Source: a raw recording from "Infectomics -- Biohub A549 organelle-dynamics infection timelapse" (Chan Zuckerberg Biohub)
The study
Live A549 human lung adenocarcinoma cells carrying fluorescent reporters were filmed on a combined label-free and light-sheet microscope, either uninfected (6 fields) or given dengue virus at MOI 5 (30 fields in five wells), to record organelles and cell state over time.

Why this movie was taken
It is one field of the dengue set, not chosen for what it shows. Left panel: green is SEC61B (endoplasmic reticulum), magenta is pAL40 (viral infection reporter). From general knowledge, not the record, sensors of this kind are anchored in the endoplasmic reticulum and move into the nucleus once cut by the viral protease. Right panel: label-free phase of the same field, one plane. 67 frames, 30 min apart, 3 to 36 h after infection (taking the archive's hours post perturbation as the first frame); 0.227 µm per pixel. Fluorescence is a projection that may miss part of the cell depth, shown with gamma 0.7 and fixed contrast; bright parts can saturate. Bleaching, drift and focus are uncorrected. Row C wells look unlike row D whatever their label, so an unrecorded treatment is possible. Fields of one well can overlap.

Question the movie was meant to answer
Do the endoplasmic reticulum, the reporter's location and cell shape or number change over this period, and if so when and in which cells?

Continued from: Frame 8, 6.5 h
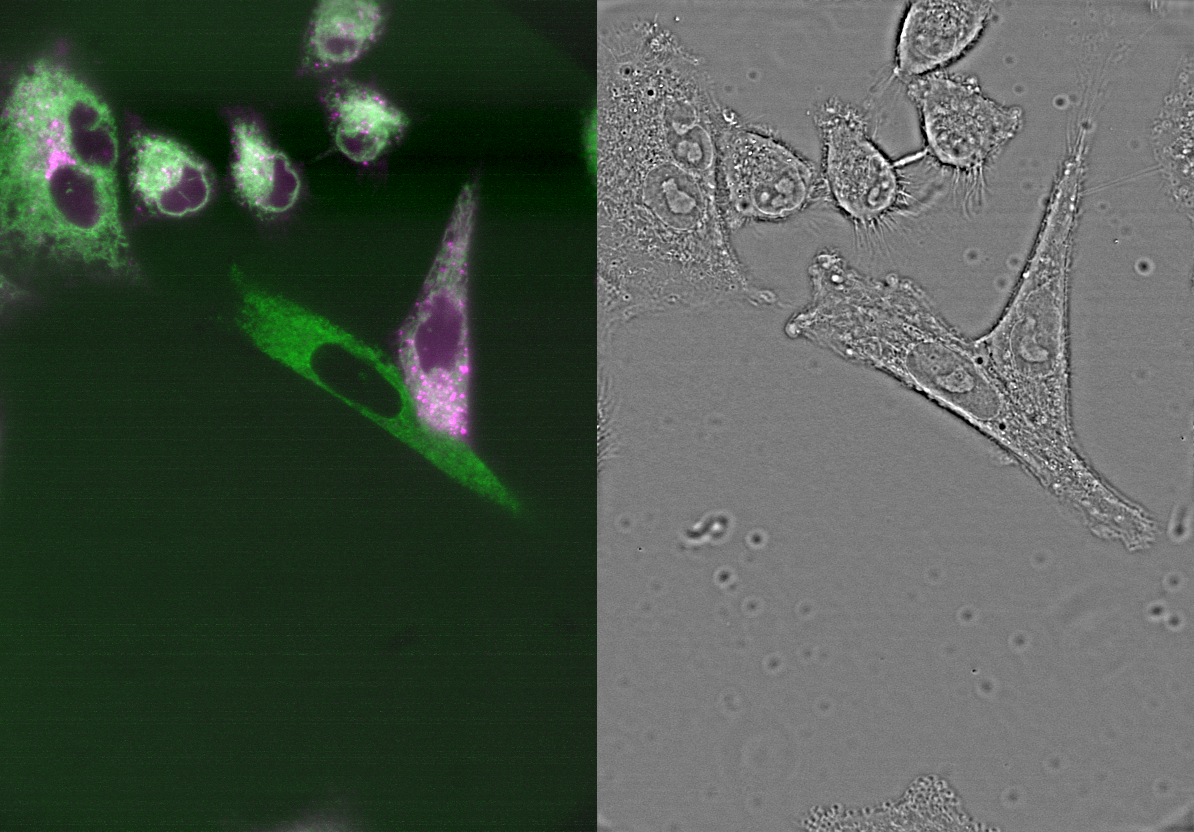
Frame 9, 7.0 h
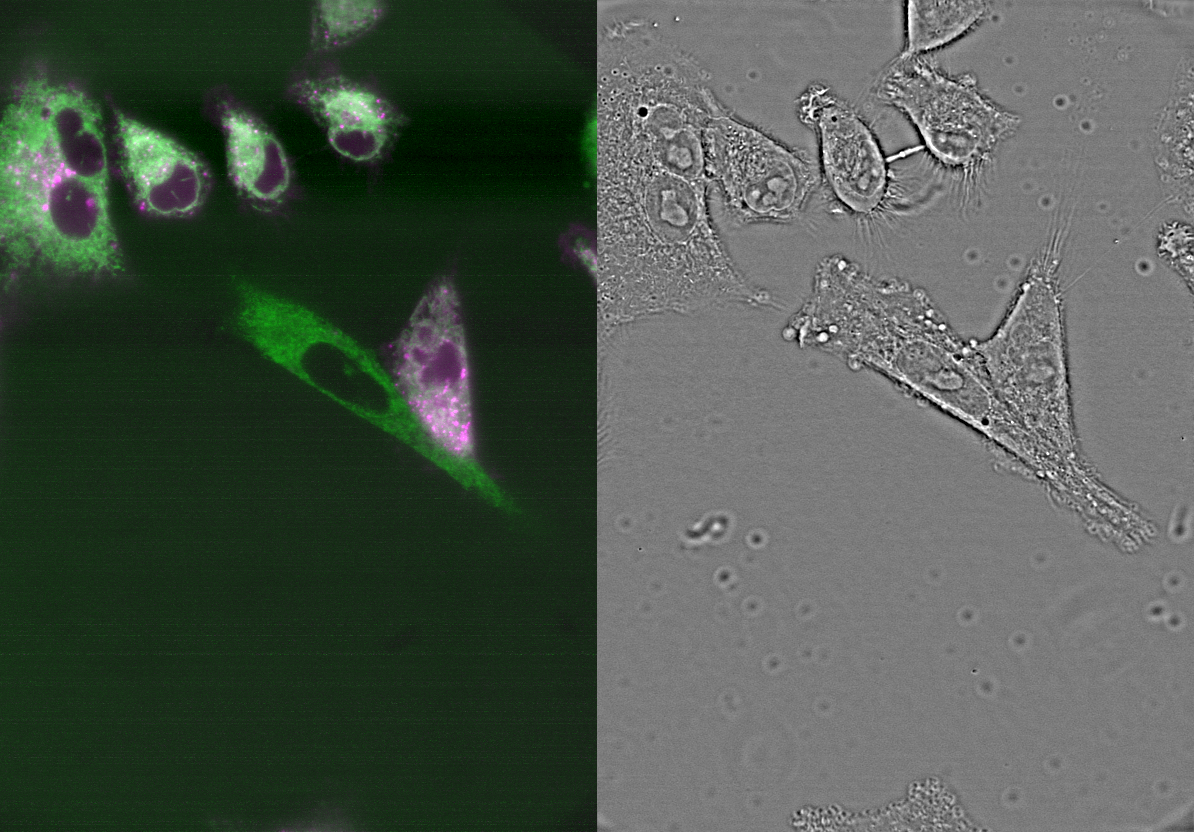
The upper-right cell is completing the rear retraction that began at 6.0 h: its long tail has shortened sharply into a broad triangular body, leaving fine retraction fibres. With tension lost, its nucleus has crumpled. The ER-free area is smaller and irregular, and separate patches beside it carry similarly weak pAL40, so they are more likely lobes divided by envelope folds than vacuoles, though vacuoles remain possible. The cell stays spread, arguing against mitotic entry, and its nuclear pAL40 does not clearly rise.

The daughters remain tethered by their straight bridge, so abscission is still unfinished. The left one has become smoother and more ovoid with a kidney-shaped nucleus, and the right one's nucleus is larger and better outlined, supporting early-G1 expansion. Both stay pAL40-dim.

The small cell beside the binucleate cell spreads to meet its edge and now shows two envelope folds. The binucleate cell has a new round, ER-excluding vacuole beside its lobed nucleus, in keeping with the earlier macropinosome turnover; the lobe itself, present since 3.0 h, is nuclear. Its pAL40 cluster disperses again, so this cluster's organisation fluctuates rather than following a steady infection trend.

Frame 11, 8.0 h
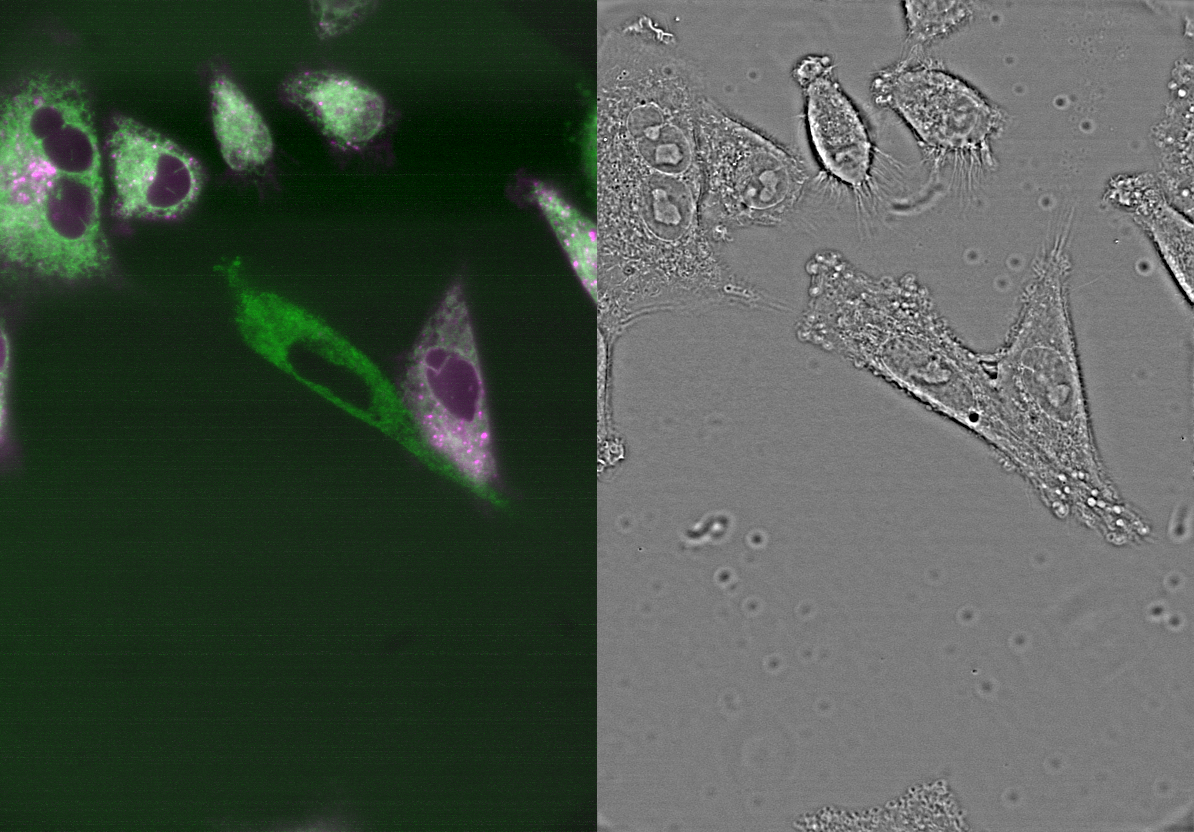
The sister cells have separated: the bridge vanished within 30 min of 7.0 h, briefly leaving a short stub on the left daughter. Abscission is likely, though tension could have snapped it. Both daughters then became compact. Dense SEC61B now overlies their nuclei, although phase still outlines the nuclei, so thicker cell bodies probably carry ER above or below them. This hides their nuclear pAL40.

In the upper-right cell, the separate patches have merged into one large oval nucleus with a small lobe behind a SEC61B-positive fold. This supports the lobed-nucleus reading over vacuoles: the nucleus crumpled when the rear recoiled and has since re-expanded. pAL40 puncta are dimmer and sparser, but nuclear signal does not clearly rise.

The binucleate cell's vacuole of 7.0 h has gone again by 7.5 h, while the round lobe of its nucleus stays, with its own phase outline and nucleus-like pAL40. The spindle-shaped cell extends fine ER tubules at its broader end while its narrow end recedes slightly, hinting at changing polarity. No visible nucleus shows convincing reporter cleavage.

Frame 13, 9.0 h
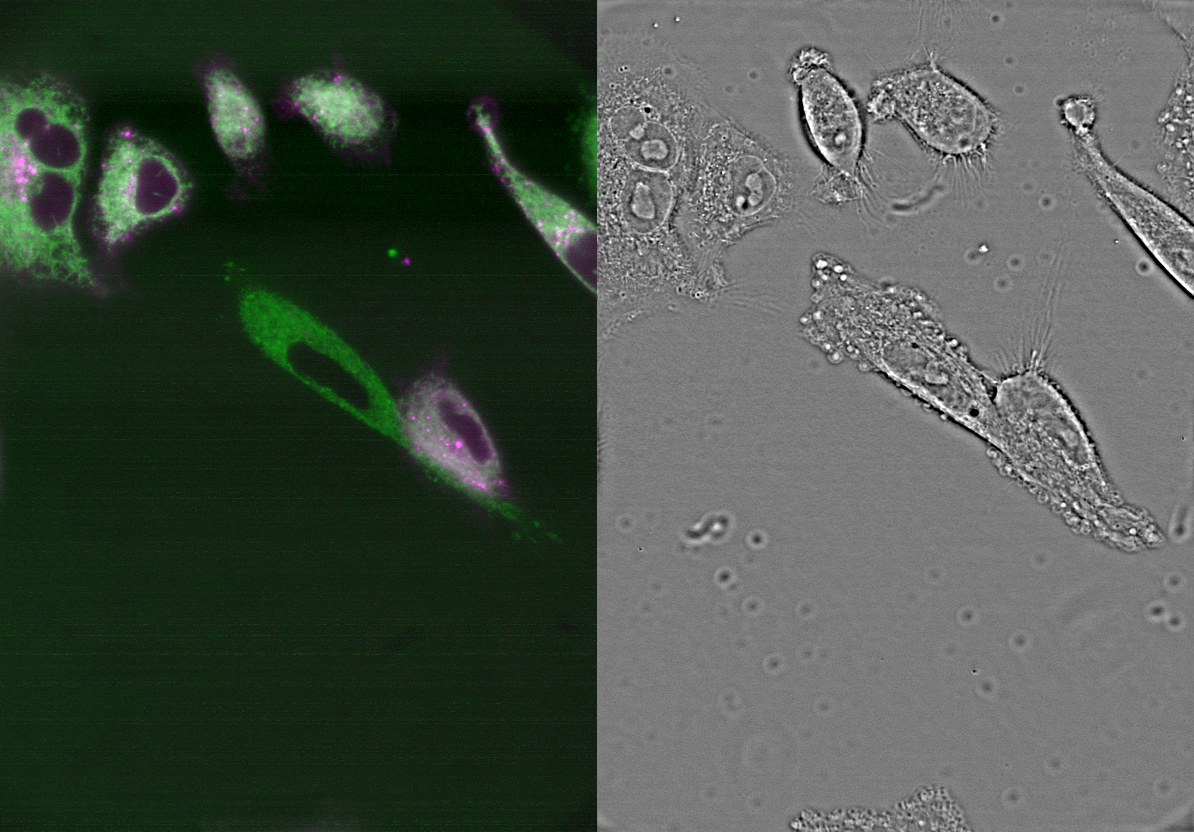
The upper-right cell pulls in its remaining rear, slowly until 8.5 h and then fast, changing from a triangle to a compact oval and leaving a fan of retraction fibres. Adhesion release under actomyosin contraction is the likely cause. Its ER-free nuclear area narrows and is pushed to one side, with phase showing a thick cell edge, so ER probably overlaps the nucleus as the body thickens. Its pAL40 puncta become fewer, while one large punctum stands out, perhaps from clustering or fusion. Mitotic entry is possible but unproven.

The spindle-shaped cell's ER extends farther at the narrow end, while fine tubules withdraw from the broad end; this weakens my 8.0 h hint of a polarity change. A neighbour at the field edge sends out a thin, bulb-tipped process.

The daughters' pAL40-dim nuclei reappeared at 8.5 h before ER hid them again. No visible nucleus gains pAL40, so reporter evidence of viral protease remains absent.

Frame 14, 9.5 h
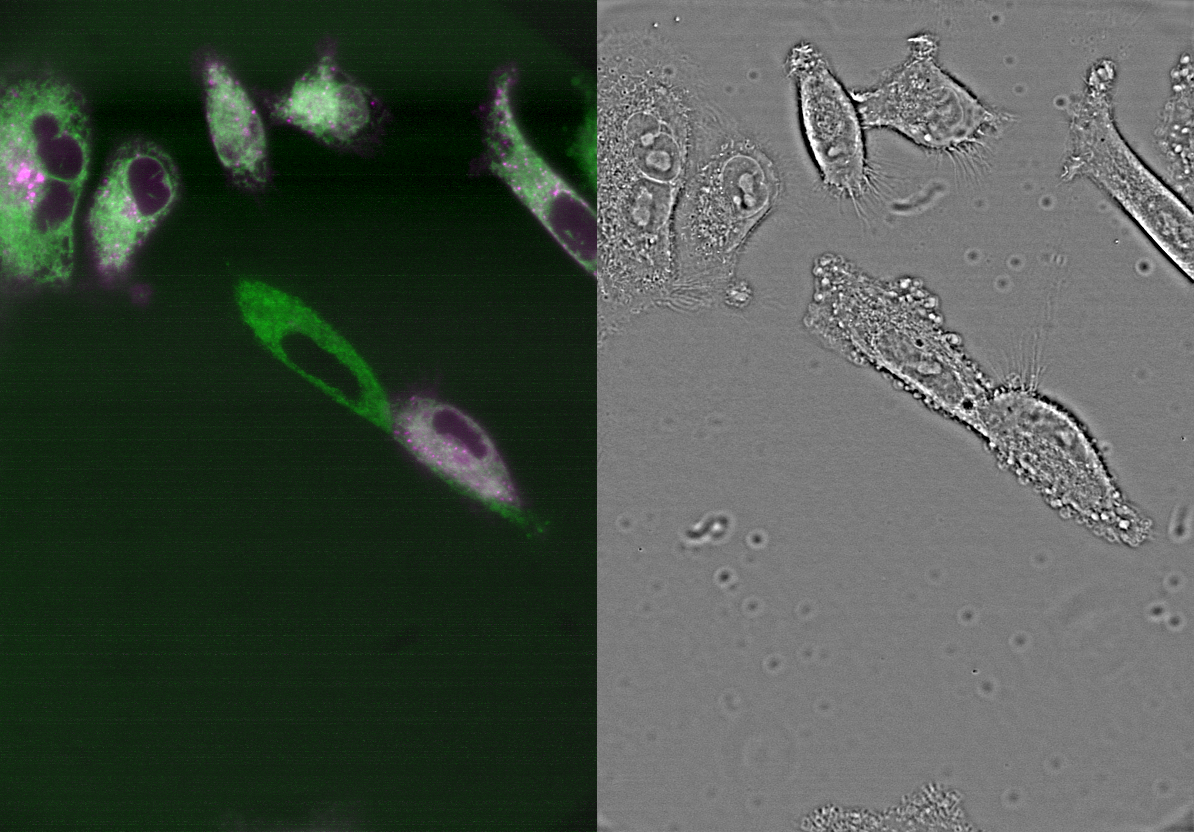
The upper-right cell is relaxing after its rear retraction rather than entering mitosis. Its nucleus has become a smoother oval, more central and still sharply bounded by ER, which argues against the mitotic entry I raised at 9.0 h. Its large pAL40 punctum is no longer distinct, and smaller puncta lie along the side facing the spindle-shaped cell, so dispersal or movement out of the imaged depth is possible.

Elsewhere, protrusion is being redistributed. The edge cell's thin process has broadened and filled with ER and pAL40 puncta, suggesting that organelles follow the stabilised protrusion. The right daughter has changed from oval to angular and extends a process that touches its sister, so separation did not prevent renewed contact. The small cell beside the binucleate cell carries its folded nucleus forward, leaving a narrowed, bulb-tipped rear containing pAL40 but little SEC61B.

The spindle-shaped cell loses the fine ER specks beyond its broad end but keeps sparse ER fragments at its far tip, so its reach at the narrow end holds. Visible nuclei show no convincing pAL40 gain.

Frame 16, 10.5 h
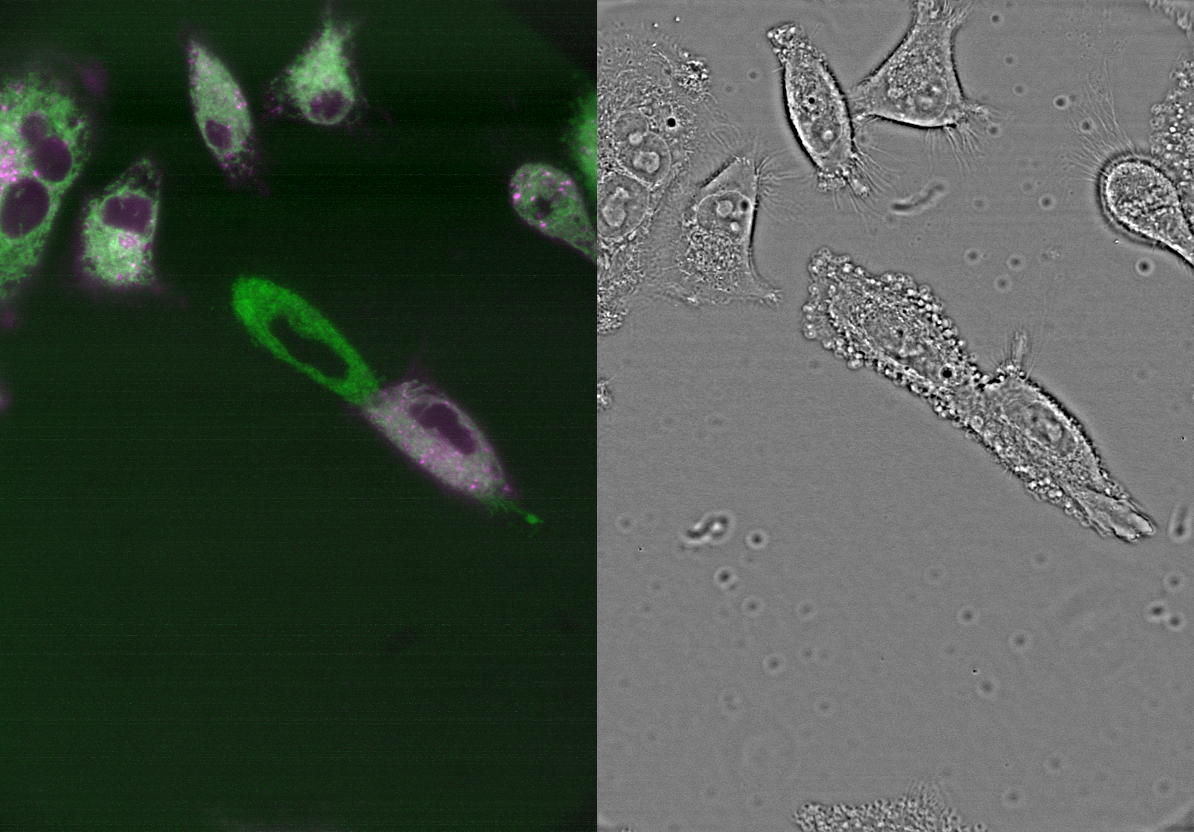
The right-edge cell has probably entered mitosis. By 10.0 h its nucleus had advanced into the broadened protrusion; by 10.5 h the cell had pulled in to a thick, smooth, rounded body ringed by retraction fibres. Its large nucleus with a sharp SEC61B rim is replaced by a small, irregular ER-free core without one, while pAL40 puncta scatter outward. These are the changes the elongated cell showed at 5.5 h, so nuclear-envelope breakdown is likelier than ER simply covering the nucleus; the cell still tapers at one side, so rounding is unfinished.

The daughters' pAL40-dim nuclei are visible again, each displaced toward one end, and the right daughter spreads into a triangle with a longer leading process. The small cell beside the binucleate cell reabsorbs or sheds its bulb-tipped rear after 10.0 h and widens into a triangle, while its nuclear folds persist.

The spindle-shaped cell's nucleus shifts toward its broad end as its far ER strand thins to a beaded thread. The tip itself stays put, so ER is drained from the process while the process remains. Visible nuclei still show no convincing pAL40 gain.

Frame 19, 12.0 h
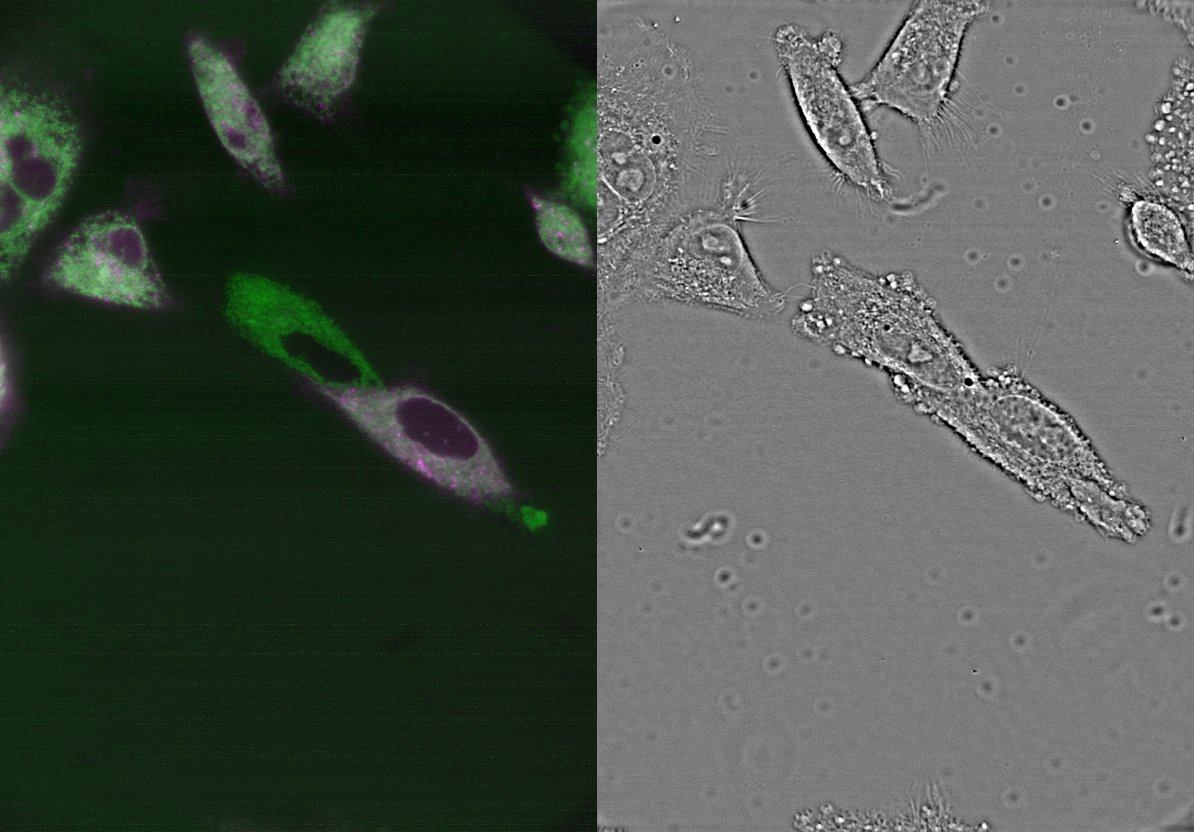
The right-edge cell has probably divided. It slides partly out of view but stays a smooth sphere at the edge at 11.0 and 11.5 h, tethered by retraction fibres to its old footprint. At 12.0 h a much smaller, compact cell lies there, already pushing a pAL40-rich tip along the same fibres, which fits a daughter beginning to respread; the sister would lie outside the field, so the split itself was not seen.

The spindle-shaped cell is moving ER back into its far end: the SEC61B-positive, pAL40-poor bead beyond its neighbour grows steadily from about 9 to 30 µm², while the nucleus shifts slightly that way. Its broad end also fans out with fewer marginal blebs, suggesting it is stretching from both ends.

The upper-right cell's creased nucleus opens into a large, smooth oval, mostly by 11.5 h. Flattening or unfolding is the likeliest cause, and the nucleus stays pAL40-dim despite its greater exposed area.

The left daughter lengthens and an ER-lined fold divides its nucleus, while ER hides the right daughter's nucleus by 12.0 h. The small cell beside the binucleate cell draws in its upper margin and spreads sideways. Reporter evidence of viral protease remains absent.

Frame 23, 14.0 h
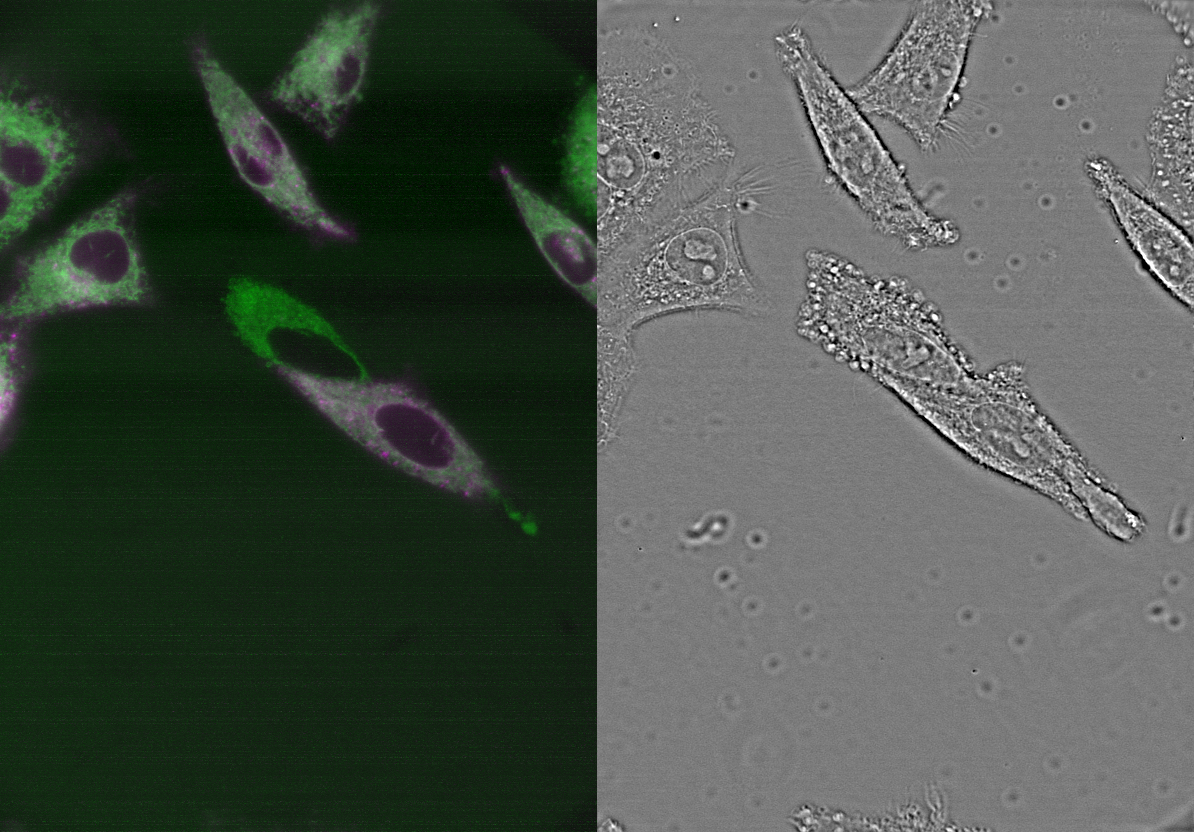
Several A549 cells are flattening and polarising after earlier contraction, still without reporter evidence of viral protease. The compact right-edge cell, probably a new daughter, elongates into a spindle by 12.5 h, and its nucleus later emerges from the overlying ER. The left daughter also becomes spindle-shaped: a pAL40-containing, SEC61B-poor, blebby front forms first, then narrows as ER reaches farther toward it by 14.0 h, consistent with organelles following protrusion.

The small cell beside the binucleate cell briefly extends a thin, bulb-tipped process at 12.5 h, then spreads to the opposite side. Its partly hidden nucleus opens into a large, rounded profile with short SEC61B streaks, probably remnants of envelope folds. The right daughter's nucleus also reappears as its ER loosens. All these nuclei stay pAL40-dim.

The spindle-shaped cell clears the blebs from its broad end at 12.5 h, opening a smooth, thin margin, but they are back by 13.0 h, so its blebbing is reversible within 30 min. Its far ER lump then nearly vanishes at 13.0 h and has partly re-formed on a thread by 14.0 h. Phase shows the process throughout, so ER can leave and return without full cell retraction.

